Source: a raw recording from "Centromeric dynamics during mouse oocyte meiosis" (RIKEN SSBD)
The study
Confocal time-lapses of mouse oocytes in meiosis, concerning SUMO, PIAS ligases, Sgo2 and PP2A at centromeres, and centromeric cohesion.

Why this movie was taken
It is one of a set of recordings of oocytes expressing tagged SUMO1, SUMO2 or SUMO3 in the conjugatable (gg) form, apparently to compare where each goes; here it is SUMO2, going by the folder name. "NG" is probably mNeonGreen. No drug or other treatment is stated. Left panel: fluorescence, a maximum projection of 10 planes 2.7 µm apart; green is tagged SUMO2, magenta is not named but is probably H2B-mCherry (chromosomes). Right panel: transmitted light, middle plane only. The field is 30 µm (0.085 µm per pixel), so only part of the oocyte is seen. 63 frames, about 10 min apart, 0 to 619.8 min; 31 are missing and black. The starting stage is not recorded. Whole-field jumps are probably re-centring. Images are smoothed, gamma 0.8, with contrast fixed per channel for this movie, so a weak channel can show mostly background; bleaching is uncorrected. Projection can overlay objects at different depths.

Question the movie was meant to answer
Where is tagged SUMO2 in the oocyte relative to the chromosomes, and does its distribution change over time?

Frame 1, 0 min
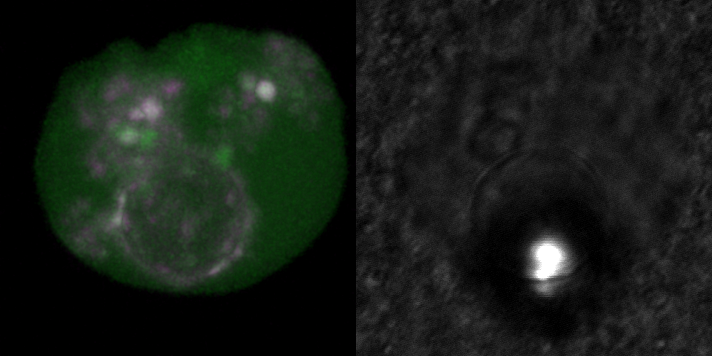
The oocyte is still in prophase I arrest, with an intact germinal vesicle (GV, its large nucleus), and tagged SUMO2 is mostly inside that nucleus. SUMO2 fills the nucleoplasm to a sharp edge, against near-black surrounding cytoplasm. Nuclear enrichment is expected, since many SUMO ligases and targets are nuclear, but diffuse signal cannot separate free from conjugated SUMO2.

The probable H2B marker shows partly decondensed chromatin as a thin, uneven shell around a large nucleolus, plus scattered patches whose bright clumps are probably chromocentres, clustered pericentromeric heterochromatin. Transmitted light shows the nucleolus as a smooth, refractile sphere, with a smaller round body beside it, perhaps a second nucleolus. SUMO2 coincides with several chromatin clumps and parts of the shell, and also forms foci with little chromatin signal, including one at the nucleolar margin. These could be nuclear SUMO bodies; overlap in projection does not prove contact.

When meiosis resumes, CDK1 activity normally drives GV breakdown and chromosome condensation, and a spindle forms. Separase then cuts arm cohesin at anaphase I, while Sgo2–PP2A protects centromeric cohesin so sister chromatids stay paired until meiosis II. PIAS ligases promote SUMO attachment. The recording asks whether SUMO2 disperses or concentrates on chromosomes or centromeres as the nucleus opens.

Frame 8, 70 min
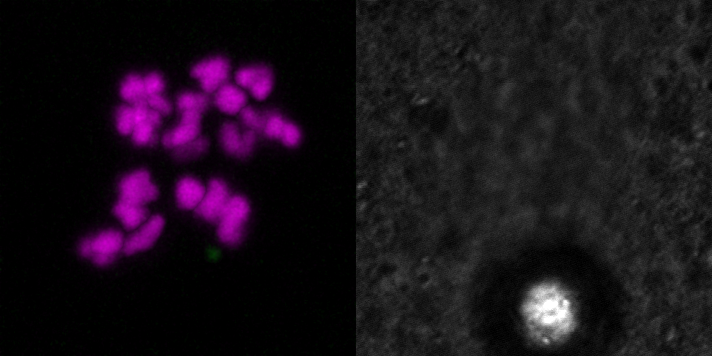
The oocyte has resumed meiosis: its germinal vesicle, still intact with SUMO2 inside at 10 min, has broken down by 70 min. The chromatin has condensed into separate thick, lobed bodies, probably single or overlapping bivalents (paired homologues). Packing histones more tightly probably explains much of the brighter H2B signal. The chromosomes lie scattered and unaligned, as in early prometaphase I, and the nucleolar outline has gone. The bright transmitted-light spot remains, so it should not be read as the nucleolus.

The nuclear SUMO2 pool has fallen to near background. Release into the much larger cytoplasm could dilute it more than twentyfold, assuming a typical 75–80 µm oocyte, so the loss need not mean SUMO2 was destroyed. Bleaching or deconjugation could contribute. At this contrast no SUMO2 shows on chromosomes or centromeres, though weak conjugates could be missed. One faint focus lies just off the chromosomes, perhaps a surviving nuclear body; the missing frames hide its origin.

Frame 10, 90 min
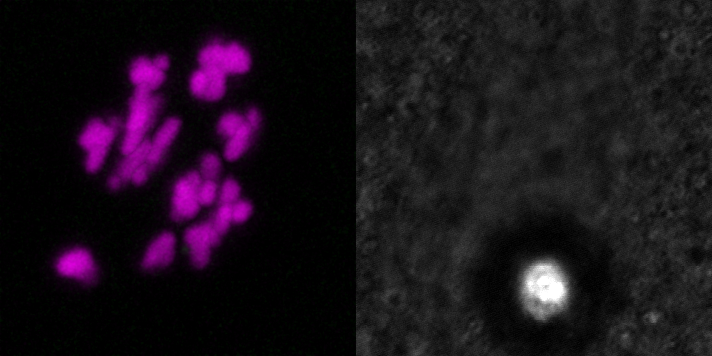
The bivalents are still unaligned in prometaphase I, but their arrangement has changed within 20 min. Several are now longer and narrower, and a group on one side lies roughly parallel, where at 70 min most were rounded, lobed bodies. Continued condensation and pulling or pushing by microtubules probably both contribute. In other mouse oocytes, microtubules from many organising centres sort chromosomes at this stage, before stable kinetochore attachments form. No spindle is labelled here, and a bivalent that turns side-on would also look longer in projection. There is no metaphase plate, and one chromosome mass lies well apart from the rest. The chromosomes moved too far between frames to match individually.

The SUMO2 focus seen off the chromosomes has almost gone, leaving at most a trace beside the lower bivalents. It may have dissolved, bleached or left the imaged depth. SUMO2 still shows no detectable enrichment on chromosomes or centromeres, so the reorganisation occurs without visible SUMO2 recruitment at this contrast.

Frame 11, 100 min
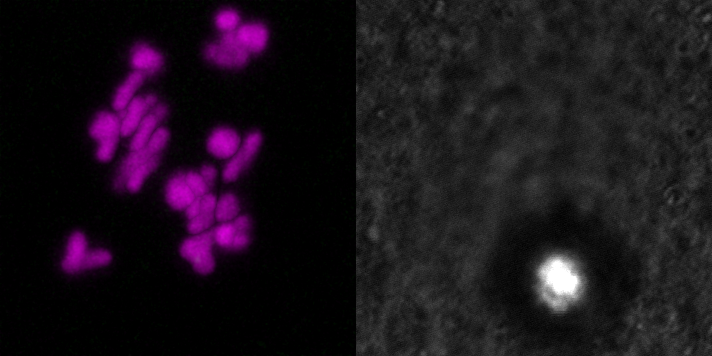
The bivalents are still in unaligned prometaphase I, now more clearly resolved as separate bodies. On one side, material that was partly merged at 90 min appears as several slender rods about 4 µm long, lying side by side. Their persistent parallel order fits a shared directional force, probably from bundling microtubules, though the spindle is unlabelled and further condensation may also sharpen them.

Elsewhere, individual chromosomes are reorienting. The outlying compact mass has opened into a V, which could be one bivalent bent at or near a chiasma, or two overlapping chromosomes. A round body now lies beside a rod, perhaps a bivalent seen end-on. The cluster at the opposite edge has shifted 2–3 µm outward while the parallel group moved less, so this is not simply re-centring. Chromosomes are therefore not yet congressing to a plate.

The SUMO2 focus persists as a small faint spot that now overlies the lower bivalents, probably the same remnant seen beside them at 90 min, although projection cannot show whether it touches a chromosome. No general SUMO2 enrichment is visible on chromosomes or centromeres.

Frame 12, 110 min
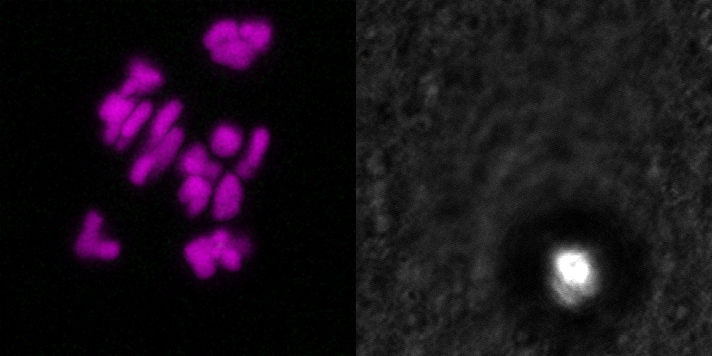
The bivalents are still being rearranged in prometaphase I, moving locally rather than congressing to a common plate. The lower chromosomes have drawn together into a tighter cluster and separated from the central group, which has regrouped into a few thicker bodies. The distant upper cluster is also more compact. On the other side, the rods stay roughly parallel while changing their spacing, so whatever orients them persists. Uneven microtubule forces probably explain this, although some merging may be overlap in projection. The outlying V moves about 2 µm yet keeps its shape, favouring one bent bivalent over two chromosomes that happen to cross; part of that shift may be cytoplasmic or stage drift.

SUMO2 shows no general chromosomal or centromeric enrichment. The small SUMO2 focus still overlies the lower cluster, having kept company with those bivalents as they moved. It could be a surviving nuclear body caught up with them, but projection cannot establish attachment to a chromosome.

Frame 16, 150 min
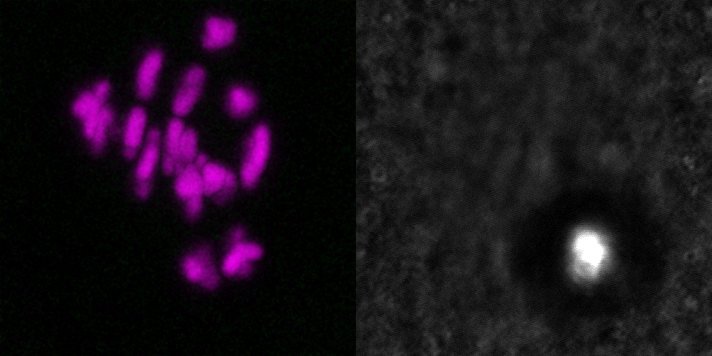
The bivalents remain in prometaphase I but now share a common orientation across much of the group. At 110 min, the slanted rods lay mainly on one side. By 150 min, rods on both sides and in the centre point in nearly the same direction, suggesting that microtubule forces are becoming organised along one axis, probably that of a forming bipolar spindle. Several rods have lengthened from about 5 to nearly 6 µm, and some have fainter, narrower ends. This could mean that homologues joined by chiasmata are being pulled apart at their centromeres, although turning side-on would also lengthen them in projection.

The lower cluster has split in two and the upper one is smaller, but chromosomes still span about 23 µm along the rods' axis, so no plate has formed. The V is no longer identifiable; it may have joined another group or left the imaged volume during the missing frames.

The SUMO2 remnant is no longer apparent. A very faint SUMO2 haze now fills the region around the chromosomes, slightly brighter than the cytoplasm beyond but not following the bivalents themselves. It could be weak retention in the spindle region, or simply space free of organelles. The overall cytoplasmic signal is also creeping up, probably as tagged SUMO2 accumulates.

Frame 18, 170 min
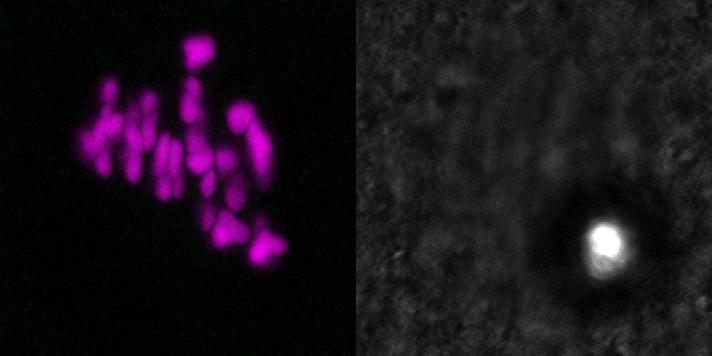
The bivalents are gathering toward a common zone in prometaphase I while keeping their shared orientation. Their spread along the rods' axis has fallen from about 23 to 19 µm: the lower clusters moved up toward the central group as the uppermost mass moved down. These opposite movements cannot be simple drift, so this is the first convincing sign of congression, probably by microtubule and motor forces within a forming bipolar spindle. The rods on one side now stand almost parallel in a staggered row, whereas the rod on the other side has swung the opposite way, so its attachments or the local fibres are probably still changing.

Two neighbouring rods, each nearly 6 µm long, show a narrowing about two-thirds along. This would fit bivalents stretched across a chiasma, although end-to-end overlap could look similar. Several chromosomes remain outlying, so there is still no metaphase plate.

SUMO2 remains undetectable on chromosomes and centromeres at this contrast.

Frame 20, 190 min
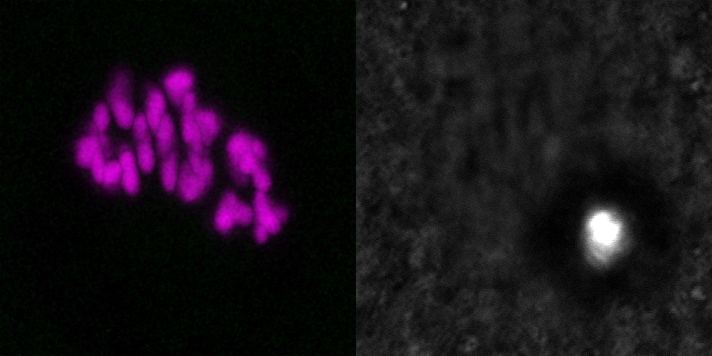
The bivalents are continuing to congress in prometaphase I. Their spread along the rods' shared axis falls from about 20 to 15 µm in 20 min, while the group stays about 18 µm wide, so they are gathering along one axis rather than shrinking together as a whole. The uppermost mass moves about 2.5 µm inward and the lower clusters come about 2 µm the other way, although roughly 1 µm of that second shift may be drift, since the refractile body moves with them. This pattern fits chromosomes being moved toward the equator of a forming bipolar spindle, probably by kinetochore fibres and motors.

Alignment is still incomplete. The chromosomes on the right formed an arch at 180 min and a compact group by 190 min, so their attachments are probably still being revised. The rods have also tilted together slightly, perhaps as the spindle turns. Two lower clusters remain outlying, and there is no tight metaphase plate.

SUMO2 remains undetectable on chromosomes and centromeres, so congression proceeds without visible enrichment at this contrast.

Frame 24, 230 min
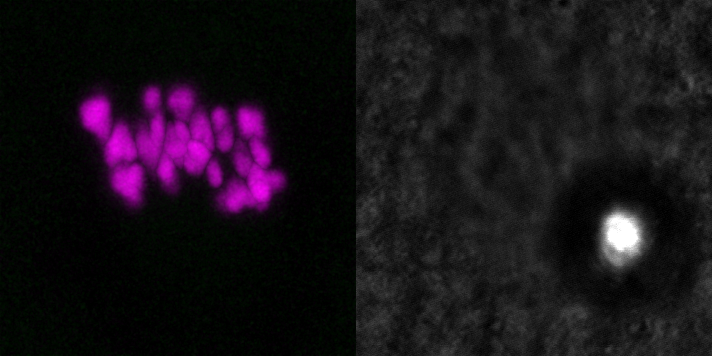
The bivalents are congressing into a broad band, still in prometaphase I. Their spread along the shared axis falls from about 15 to 11 µm in 40 min, rather more than half of it after 210 min, while the group stays about 17–18 µm wide. The detached lower cluster joins the group beside it after 210 min, moving about 1.5 µm inward although the refractile body does not follow, so drift cannot explain it. The band now lies across the rods' axis, as expected if kinetochore fibres and motors are gathering bivalents at the equator of a bipolar spindle, which remains unlabelled.

The band is still nearly two bivalent lengths deep, and one mass protrudes at its upper left corner, so this is not a metaphase plate and nothing yet shows that the arrangement is stable. Many of the long rods have given way to shorter, thicker bodies, perhaps through tilting, changing tension or overlap. There is no clean gap between two chromosome sets, so this is not anaphase.

SUMO2 remains a faint haze around the whole chromosome group, without a detectable peak on bivalents or centromeres.

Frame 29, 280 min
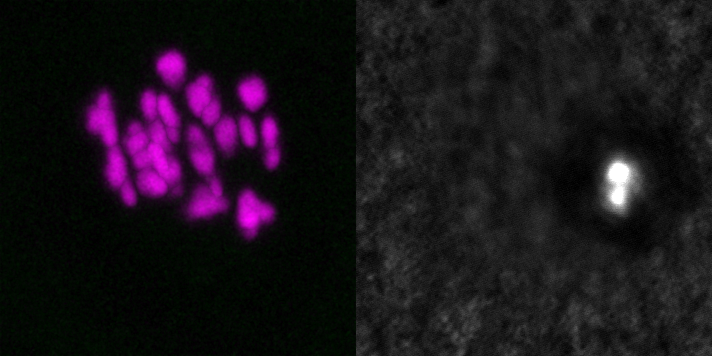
The bivalents have not settled into a metaphase plate: they spread out again along the rods' shared axis, and the oocyte is still in prometaphase I. The chromosome group deepens from about 11 µm at 230 min to nearly 14 µm at 240 min and 16 µm at 280 min, while its width stays near 17 µm. By 240 min, one mass projects above the group and another at its lower right pulls about 1.5 µm away, although the refractile body barely moves. The compaction at 230 min was therefore reversible.

Many rods still lie parallel, so a common spindle axis probably persists. Unstable or incorrect kinetochore attachments could let bivalents slide poleward, as in error correction in other mouse oocytes, but a plate tilting toward the viewer would also look deeper in projection. Chromosomes still occupy the middle, without two clean sets, so this does not look like anaphase.

Between 240 and 280 min the refractile body slips about 3 µm along the rods' axis relative to the chromosomes, so the chromosome group may be moving through the cytoplasm, or the body may be moving past it.

SUMO2 remains undetectable on chromosomes and centromeres at this contrast.

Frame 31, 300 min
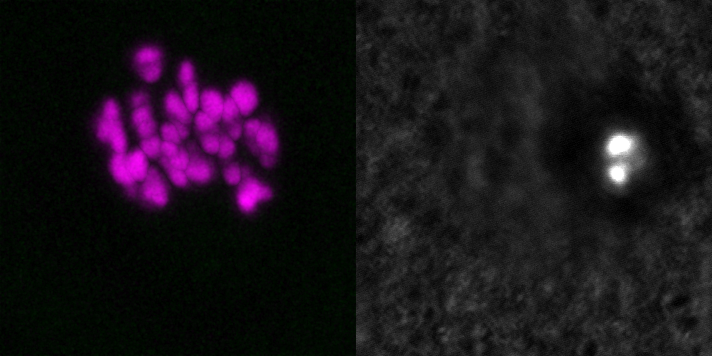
The bivalents are still being repositioned in prometaphase I and have only partly regathered. Their spread along the rods' axis falls from about 16 to 14 µm, reversing some of the loosening since 230 min. The lower cluster near the middle has merged into the group, while the right-hand round body moves slightly inward. The lower-right mass rises about 1.5 µm, but the refractile body rises about 2 µm, so that movement could be drift. One upper mass stays outlying and shifts nearly 2 µm sideways, so there is still no plate.

A slender, two-lobed rod about 4 µm long now projects from the upper edge, and the outlying mass also looks two-lobed. Each could be a bivalent with its homologues facing opposite poles, though overlap is possible. Repeated loosening and gathering suggests kinetochore attachments are still being revised, although spindle tilt could contribute.

SUMO2 remains undetectable on chromosomes and centromeres at this contrast.

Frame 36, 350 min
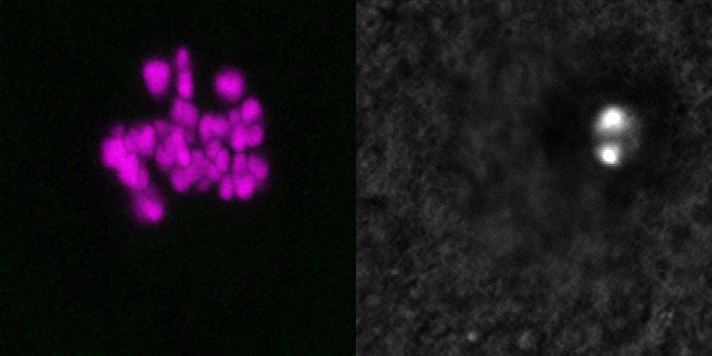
The bivalents have sorted into a core that is aligning and a few that fail to stay with it, so the oocyte is still in late prometaphase I. By 340 min the central chromosomes had drawn into a band about 5–6 µm deep, and the lower-right mass, outlying at 300 min, had joined it. The whole set still spans about 15 µm because chromosomes remain outside the band on both sides. The slender two-lobed rod has moved clear of the group, and a lower-left mass, detached at 340 min, lies against the edge again at 350 min. In those same 10 min a round body at the upper right moved about 1.4 µm outward while the refractile body stayed still, so drift does not explain it.

The rod keeps its two lobes, favouring a single bivalent, perhaps stretched between poles but off-centre. Unstable attachments at some kinetochores, with others already balanced, would explain this mixed behaviour. With the middle still occupied, this is not anaphase.

SUMO2 remains undetectable on chromosomes and centromeres at this contrast.

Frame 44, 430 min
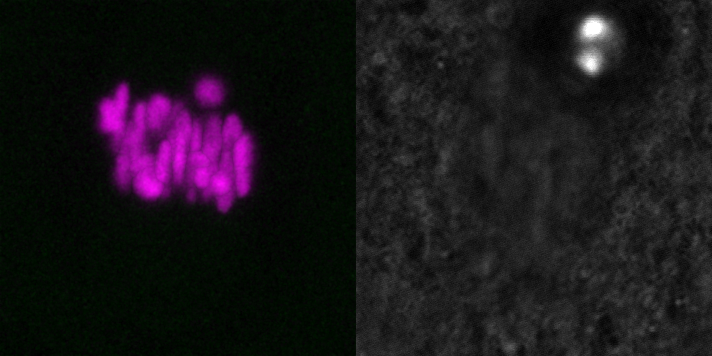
The bivalents have largely gathered into one band of parallel rods, so the oocyte is approaching metaphase I, with at least one chromosome still unaligned. The set first loosened at 360 min, when the lower-right mass separated, then regathered by 380 min. By 430 min its full depth has fallen from about 15 to 12 µm. The slender rod is no longer separate and has probably joined the band, but a round body remains just outside it.

Many rods now reach 5–6 µm and stand side by side, where shorter lobed bodies predominated at 350 min. This fits bivalents becoming bioriented and stretched, with kinetochore fibres pulling homologues toward opposite poles while cohesin-held chiasmata resist. Turning side-on could contribute. The middle is still occupied, so this is not anaphase.

The refractile body has moved roughly 8 µm along the rods' axis relative to the chromosomes, continuing the slip seen since 240 min. Spindle migration could contribute, but the body may have moved itself.

SUMO2 signal over the band is only about a quarter stronger than in the cytoplasm beside it, with a few tiny specks. This could be a first weak chromosomal signal or just the haze of the spindle region; no centromeric pattern can be claimed.

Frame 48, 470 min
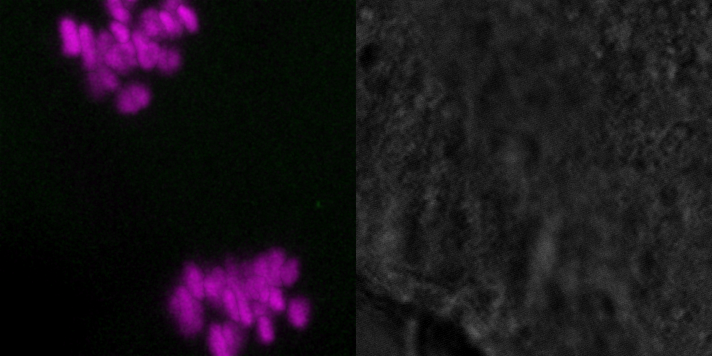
The oocyte has entered anaphase I: homologous chromosomes have separated and are moving to opposite poles. At 450 min the bivalents still filled one band of parallel rods, with a mass projecting from its lower edge. By 470 min two sets lie at least 23 µm apart centre to centre, both cut by the edge of view, with an empty gap of nearly 12 µm. The trigger was probably APC/C-driven separase activation, cutting arm cohesin and so releasing the chiasmata.

Bodies about 3 µm long, some paired side by side, replace the 5–6 µm rods, as expected for dyads whose sisters remain joined by Sgo2–PP2A-protected centromeric cohesin. A round body trails the upper set, but none is stranded midway. A smoother, streaked, granule-poor zone, probably the spindle, already ran along this axis at 450 min, when the oocyte surface first came into view at one end; that supports earlier spindle migration. The outline beside the lower set now looks indented, perhaps an early furrow, but no polar body is visible.

SUMO2 is slightly stronger over the bivalents at 450 min and over both sets at 470 min, by about a fifth to a third, too weak to map to centromeres. Nothing is concentrated between the sets; one tiny speck lies away from them.

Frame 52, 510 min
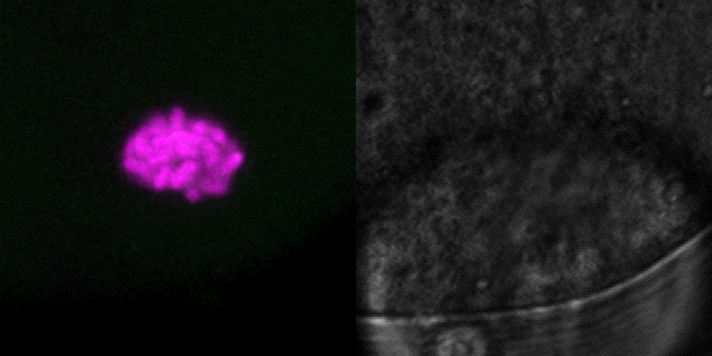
SUMO2 has now loaded onto the chromosomes as the oocyte passes from anaphase I into telophase I or just beyond. One compact clump about 10 × 8 µm has replaced the two open groups of dyads seen at 470 min, and SUMO2 covers it at roughly twice the level of the surrounding cytoplasm, brightest in small patches. Equally bright H2B gave no such signal in prometaphase, so bleed-through does not explain it. Crowding of the dyads could add to the signal, but new conjugation as CDK1 activity falls, or less removal by SUMO proteases, is a likely cause; the missing frames hide the onset.

Individual chromosomes are barely distinguishable and H2B is brighter, as expected if dyads pack together near a pole; end-on viewing could contribute. The other set is probably out of view after re-centring, although overlap in depth is possible.

Transmitted light shows a lens-shaped cytoplasmic domain about 29 µm wide, bounded by a shadowed arch and the outer cell edge. This fits a polar body pressed against the zona, but missing frames hide cytokinesis. The clump overlies the arch, so which cell holds it is unclear. A dilute SUMO2 haze ends at the cell edge, a cytoplasmic pool that has been rising since prometaphase.

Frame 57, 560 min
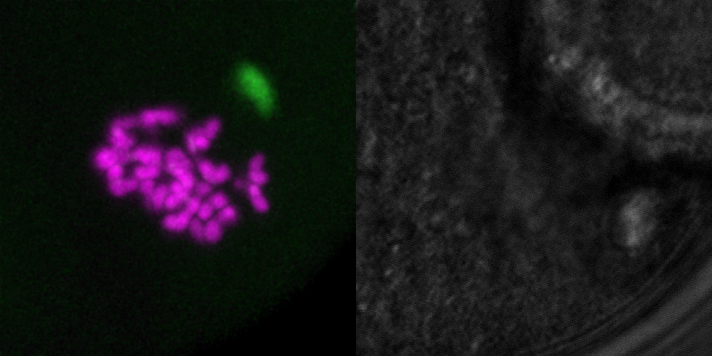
The oocyte is entering prometaphase II as SUMO2 leaves its chromosomes. The clump packed together at the end of meiosis I has opened into separate, often paired bodies, probably dyads with sisters held by protected centromeric cohesin while their arms splay. Loosening begins slowly, with internal gaps by 540 min, then accelerates, and the set widens from about 11.5 to 15 µm between 550 and 560 min. A re-forming spindle probably pushes the dyads apart. By 560 min most dyads lie beside the rounded polar body, so they are probably the oocyte's set.

SUMO2's chromosomal coat breaks up into patches by 540 min and mostly into discrete foci by 550–560 min, while the average excess over cytoplasm falls from about twofold to a quarter. About twenty foci remain at 560 min, roughly the number of dyads, though the count depends on threshold. One sits where two lobes of a dyad meet, so centromeric regions are plausible, but no centromere is labelled.

A separate SUMO2-rich body about 5 × 2.5 µm, absent at 550 min, now overlies the polar body's margin. It carries no H2B, which argues against a re-formed nucleus. The view shifted in the same interval, so it may have entered the imaged volume rather than formed; a midbody is possible.

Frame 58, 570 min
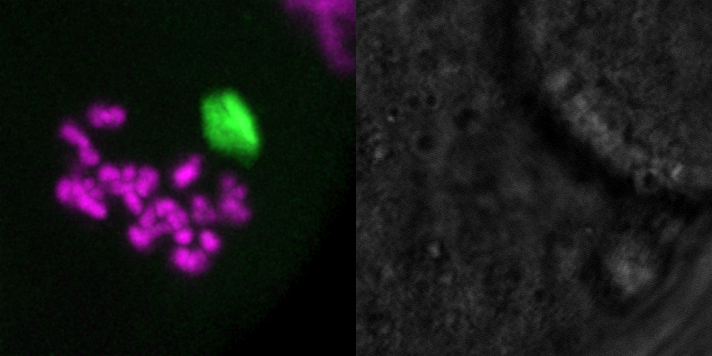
The oocyte's dyads keep spreading in early prometaphase II. The set widens from about 15 to 16 µm and deepens from about 12 to 14.5 µm, opening clear gaps around single and paired bodies. Movement in both directions fits a re-forming spindle dispersing the dyads before alignment, though tilt could add to it. A second, smoother H2B mass now shows inside the polar body outline, probably the other chromosome set, which supports assigning the dyads to the oocyte.

The SUMO2-rich body brightens and enlarges to about 6.5 × 4.6 µm, with a streak parallel to the polar body boundary. It lies roughly between the two chromosome sets, favouring a midbody or central-spindle remnant over free debris. In other mouse oocytes the midbody protein MKLP1 persists between egg and polar body into metaphase II (PMC10654508). A broad disc turning toward the viewer could explain its growth, as could SUMO2 accumulation, but the newly visible H2B mass suggests the imaged depth also shifted. Autofluorescence is not excluded by this movie alone.

The SUMO2 foci on the dyads are fading: fewer and dimmer spots remain than at 560 min. Conjugates are probably being removed or released as meiosis II begins.

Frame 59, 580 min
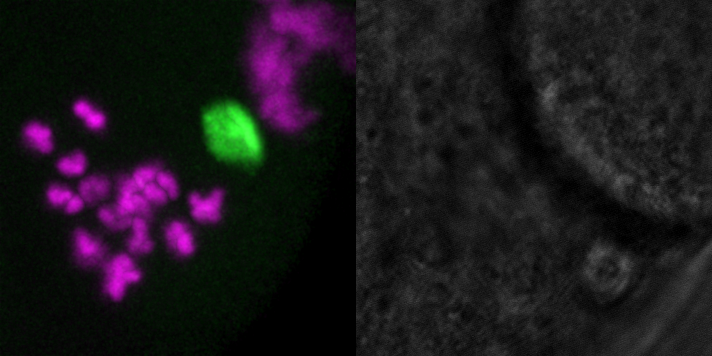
The oocyte's dyads are dispersing further in prometaphase II, most of them now standing apart around a crowded centre. The set deepens from about 14.5 to 17 µm while its width changes little, and its middle shifts roughly 2 µm away from the polar body. Microtubule forces in a re-forming spindle probably scatter them, although a small round body nearby shifts similarly, so general oocyte movement may contribute. One dyad looks like two joined lobes and another like a butterfly, consistent with splayed sister arms still held at their centromeres. No metaphase II plate has formed.

Much more H2B now shows inside the polar body, as a broad, smooth arc without distinct chromosomes. It could be decondensing chromatin, but defocus or the shifting imaged depth could also blur and reveal it.

The SUMO2-rich body stays at the polar body boundary, between the two chromosome sets, while the dyads move. That strengthens a midbody-region assembly over drifting debris. It has stopped enlarging, so continuing accumulation is not evident. On the dyads only a handful of very faint SUMO2 spots are left, so the chromosomal pool seen at the end of meiosis I is nearly gone.

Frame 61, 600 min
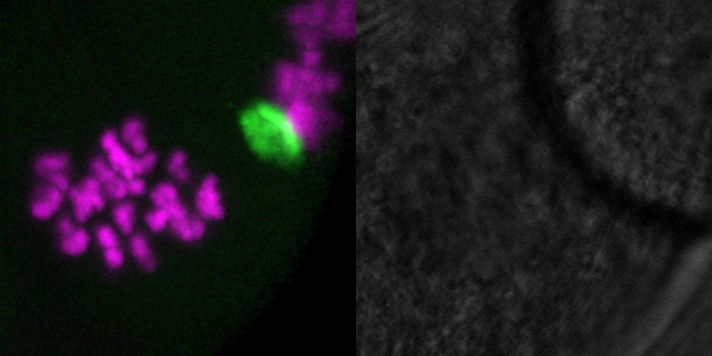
The oocyte's dyads have begun to regather in prometaphase II. Outliers seen at 580 min are no longer separate, and the set's depth falls from about 17 to 13 µm while its width stays near 16–17 µm. Several dyads now appear as slender rods, 3–4 µm long, slanting roughly the same way. Together these changes suggest microtubule forces organising along a common axis in a forming bipolar spindle, although tilt could contribute. The set is still broad and irregular, with no metaphase II plate.

The polar body's H2B has changed from a smooth arc into lumpy, connected masses. Condensed chromosomes are therefore probably still present, weakening my suggestion of decondensation, although better focus could reveal the lobes.

The SUMO2-channel body and the polar body margin shift together by about 2–3 µm, away from the dyads. This supports a structure tied to the division site. Its size hardly changes, its brightest edge still faces the polar body, and overlap with H2B there may be projection. The dyads and centromeres show no SUMO2 enrichment.

